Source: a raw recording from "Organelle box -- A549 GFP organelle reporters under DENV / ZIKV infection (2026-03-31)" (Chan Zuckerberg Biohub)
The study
Live A549 human lung adenocarcinoma cells, each well carrying one GFP-tagged organelle marker, were imaged in 3D every 6 h on a spinning-disk confocal: two uninfected wells, one Dengue-virus well and one Zika-virus well. It is a general collection for following organelles over time in infected and uninfected cells.

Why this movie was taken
It is one of 9 fields from Zika well D1 with this marker; nobody chose it for what it shows. Left: GFP-SEC61B, marking endoplasmic reticulum, as a maximum projection that may not span the cells' whole depth, reduced in size, gamma 0.7, brightest parts may saturate. Right: label-free phase of the same field, one plane, reconstructed from brightfield. No channel reports which cells are infected. Scale 0.352 µm per pixel. Only 4 frames, at 0, 6, 12 and 18 h after the first; filming began a few hours after virus was added (exact delay and dose not given). Cells can move, divide or detach unseen between frames. Bleaching, drift and focus are uncorrected. Fields of one well may overlap and are not independent replicates. Comparison movies (Dengue, uninfected) share layout and contrast.

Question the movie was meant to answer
How, if at all, do the SEC61B signal and the cells' appearance in phase change over 18 h in a Zika-virus-treated well, and how does this compare with the uninfected and Dengue wells?

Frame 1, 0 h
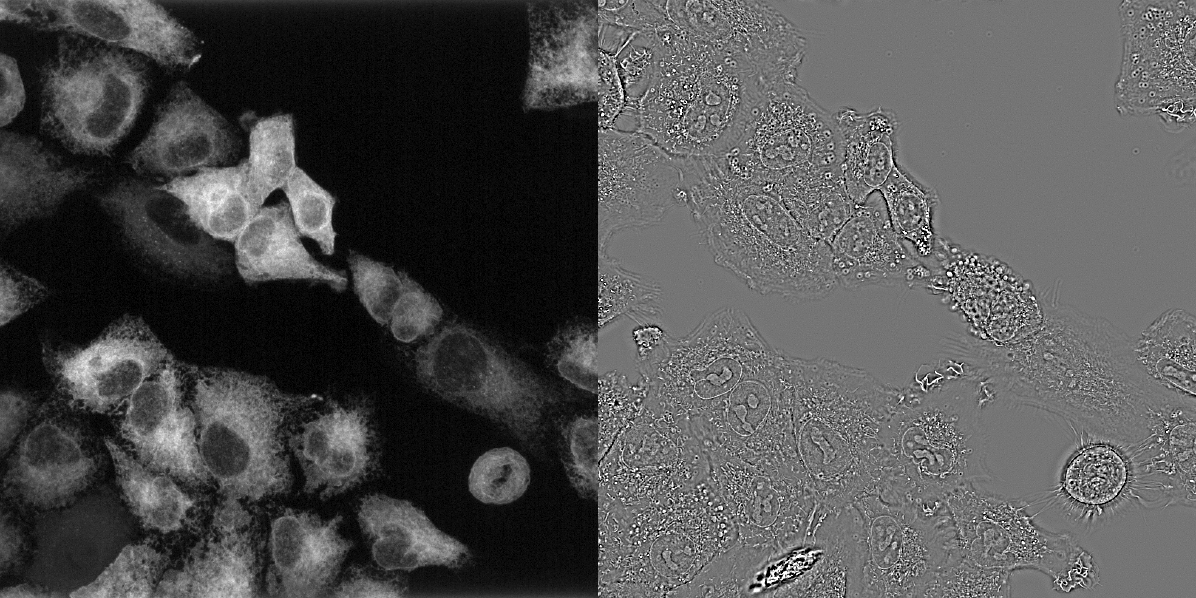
These A549 lung epithelial cells carry GFP on SEC61B, a tail-anchored subunit of the Sec61 translocon, the channel that passes new secretory and membrane proteins into the ER. The marker therefore outlines one continuous membrane system: the nuclear envelope, dense perinuclear ER and a peripheral network. Zika depends on this system. Its polyprotein is made at the ER, and other work shows that it folds ER membrane into replication compartments, often beside the nucleus, and buds new virions into the lumen. The experiment asks whether that remodelling, or cell damage, becomes visible over 18 h.

A few hours after virus addition, most cells remain spread and attached, with ER grading from bright around rimmed nuclei to a lacy mesh at thin edges. Brighter ER beside some nuclei could be early remodelling, but uninfected cells also concentrate ER there. Signal differs greatly between neighbours, from a bright compact cluster to nearly dark cells, probably reflecting unequal expression and cell thickness. One rounded cell held by retraction fibres, with a marker-poor centre, is probably in mitosis. One elongated cell is packed with refractile granules and has two nuclei or a deeply lobed one; it may be stressed. Nothing here identifies an infected cell, so this is the baseline.

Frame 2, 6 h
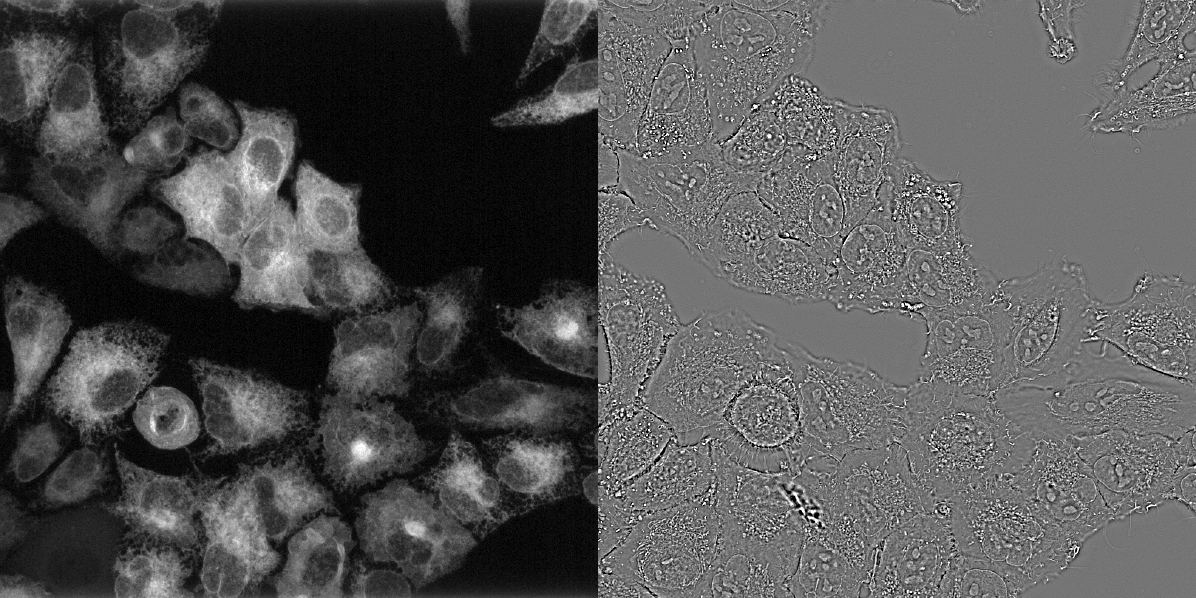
Several cells have now gathered ER membrane into one compact mass beside the nucleus, which no cell showed clearly at 0 h. At least three, in the lower and right-hand groups, carry an intense SEC61B focus about 5-8 µm across; in the two lower ones the remaining ER is already finer and less lacy than in their neighbours. One lower-edge cell instead holds thick, curved ER sheets around its nucleus. The foci fit Zika replication compartments, which in HeLa cells form as ER clusters rich in viral proteins and double-stranded RNA, rising from 16 h after infection [PMC10754076]; the delay before filming is not recorded, so the timing is plausible but perhaps early. Marker overexpression can also stack ER, yet two uninfected fields with the same marker show no such foci at this time, even in very bright cells. Infection is therefore the better explanation, although no individual cell can be called infected.

Most neighbours keep graded, lacy ER, so any response is uneven, as expected if infection is unequal or asynchronous. The bright cluster has spread, and the cells remain attached, without widespread damage in phase. A different rounded cell, with ER ringing a marker-poor centre, is probably in mitosis. The earlier rounded cell and the granular cell can no longer be identified, so their fates are unknown.

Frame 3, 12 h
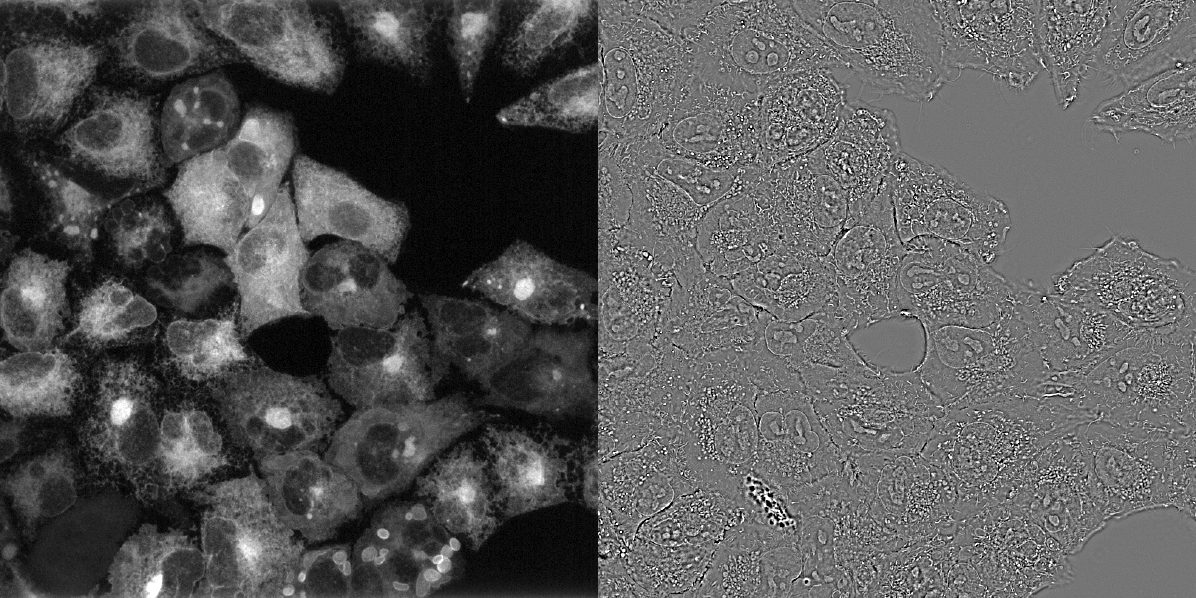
ER condensation has spread from a few cells to many: roughly ten now carry compact SEC61B masses, commonly 6-8 µm across and up to about 10 µm long, usually beside the nucleus or in a notch of it. Several of these cells keep only a dim, smoother ER outside the mass, so membrane, marker or both have probably been drawn inward. In Zika-infected HeLa cells about half the ER becomes concentrated beside the nucleus, against about a quarter in a similar region of controls [PMC10754076]. Two uninfected fields show no comparable masses at this time, which makes marker-driven stacking alone or time in culture poor explanations. Their nuclei are often notched too, so the notches cannot be credited to the masses.

The response also takes different forms. A few cells hold several smaller separate bodies instead of one mass, as when clusters form at multiple sites before converging. At the lower edge, where one cell held thick ER sheets at 6 h, two neighbouring cells now contain many bright-rimmed bodies, perhaps membrane whorls or swollen ER. Even the bright clone has one member with compact bodies beside its nucleus. Neighbours still keep a lacy network, so cells remain out of step.

Meanwhile cells have largely closed the gap between the groups, leaving one small hole. They stay spread and attached in phase, so this ER reorganisation precedes any widespread cell loss. The mitotic-looking cell's fate cannot be traced.

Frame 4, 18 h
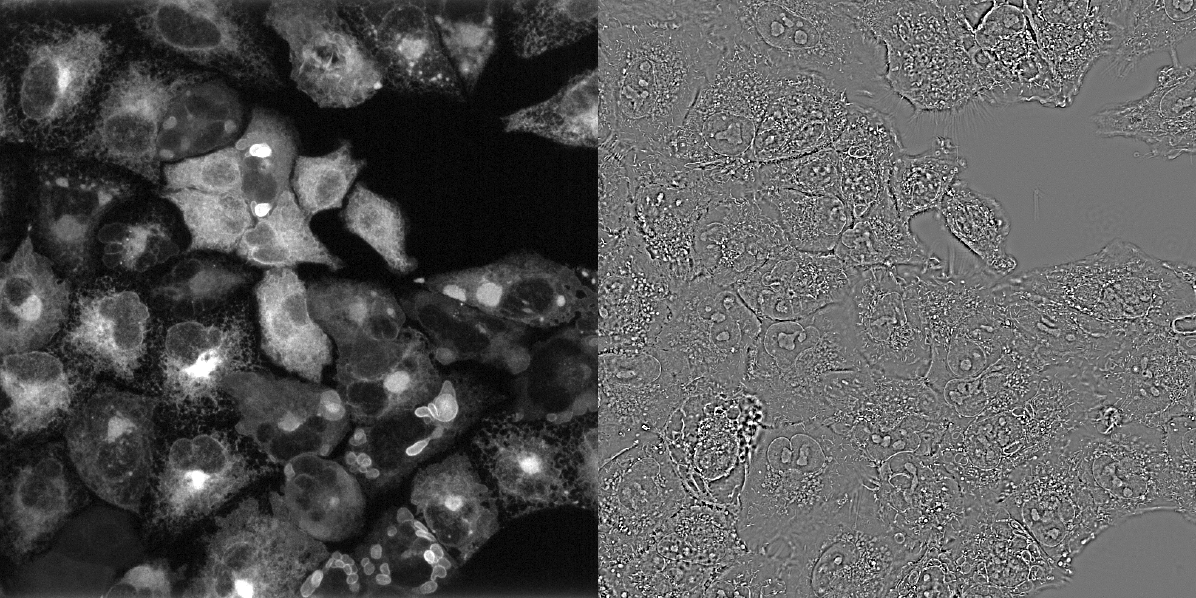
ER condensation has continued, in step with neither the whole sheet nor a single form. Two neighbouring cells that at 12 h had only graded perinuclear ER now carry intense SEC61B masses in nuclear indentations, while their peripheral mesh persists. Others look further along. The cell with clumps beside its nucleus at 12 h has probably become the one now holding elongated, bright-rimmed bodies in much dimmer ER, like the two lower-edge cells, which keep theirs. This suggests that condensed ER can reorganise into whorls or swollen compartments, though neither lumen nor virus is resolved. Another cell keeps several separate, larger bodies without gathering them into one mass.

In the lower left, what is probably the cell with a very bright mass and lacy edge at 12 h now has a fainter, irregular mass in dim ER without that mesh. In phase its nuclear region and outline stand out sharply, so it may be rounding up or damaged. The refractile granules beside it are probably not its blebs: a similar marker-free granular body lay nearby in every earlier frame.

The brightest clone mostly keeps diffuse ER, so high marker level alone does not explain masses. The member that had compact bodies at 12 h now has two saturated ones, and its diffuse ER has dimmed below its sisters'. The clone's smaller, more numerous cells probably reflect unseen divisions.

Cells have closed the central hole, but the clone has retracted along the open edge; most cells remain attached. Two uninfected fields still lack such juxtanuclear masses, apart from one retracted giant cell with spots at its rim, whereas two Dengue fields have many. The response therefore follows infection in these wells and is not unique to Zika.

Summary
These A549 cells carry SEC61B, a translocon subunit, across one continuous ER: nuclear envelope, perinuclear ER and peripheral network. Other work shows that Zika makes its polyprotein at this membrane and concentrates ER beside the nucleus in replication compartments [PMC10754076]. At 0 h, a few hours after virus addition, most cells held graded, lacy ER without compact masses. By 6 h at least three had a bright juxtanuclear focus, 5-8 µm across. By 12 h roughly ten carried dense masses, commonly 6-8 µm across and up to about 10 µm long, and some had lost their lacy edge for dim, smooth ER. Two lower-edge cells were filled with separate bright-rimmed bodies. By 18 h masses had appeared in further cells, and a third cell held elongated, rimmed bodies. Neighbours remained out of step, as unequal or asynchronous infection would predict. Meanwhile the sheet closed its internal gap, and two cells that looked mitotic (0 and 6 h) suggest continued cycling. Most cells stayed attached, so ER reorganisation did not require, and was not accompanied by, widespread cell loss.

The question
SEC61B clearly changes in this Zika field, from graded networks (0 h) to a few foci (6 h), many masses (12 h), then more masses and rimmed bodies (18 h). A second field of the same well changes likewise. Two uninfected fields, one from each well, keep graded, lacy ER throughout while their cells divide and crowd; the one exception is a giant cell that retracts by 18 h with bright spots at its rim. Two Dengue fields also fill with juxtanuclear masses from 6 to 18 h, so condensation is not specific to Zika. Counted the same way, bright compact spots (including some ordinary dense ER) rose from 18 to 58 here, 17 to 89 in the second Zika field, and 14 to 55 and 18 to 72 with Dengue, but only 22 to 23 and 12 to 21 without virus. Dengue cells mostly form one mass within a lacy network; scattered and rimmed bodies are commoner in the Zika fields, a possible difference that one well per virus cannot establish.

Phase changes much less: cells spread and fill gaps in infected and uninfected wells alike, and at 18 h one lower-left Zika cell stands out sharply and may be rounding, without general detachment. Infection is the best explanation for the masses, and marker level or time in culture alone are poor ones, but no channel shows which cells are infected or what the masses contain.

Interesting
First, at least three cells replace network ER with separate bright-rimmed bodies, two by 12 h and one more by 18 h. These could be membrane whorls or swollen ER, perhaps a later stage of condensation. In HeLa cells the reported order is the reverse, with many clusters merging into one mass [PMC10754076], so these bodies may be a separate outcome. The form is clear, but its origin is uncertain because cells cannot be followed surely between frames. Imaging every few minutes, then correlative electron microscopy with a luminal ER marker, would separate these.

Second, the brightest clone mostly keeps diffuse ER, as do even brighter uninfected cells, so high marker level is insufficient for condensation. One clone member nevertheless forms compact bodies by 12 h and its remaining ER dims by 18 h, so the clone is not wholly resistant; its other members may be uninfected or later. Confidence is moderate for marker level and low for resistance. Staining for Zika NS3 or double-stranded RNA and correlating it with marker level would test this.

Third, several nuclei are indented around masses at 12 and 18 h. Nuclei are often notched in the uninfected fields too, so the masses may simply gather in existing notches, perhaps at the centrosome, and need not press on the nucleus. Confidence is moderate for the association and low for cause. In HeLa cells nocodazole did not stop replication clusters moving toward the nucleus [PMC10754076], so centrosome and lamin labels, imaged from before masses form, would be more telling.

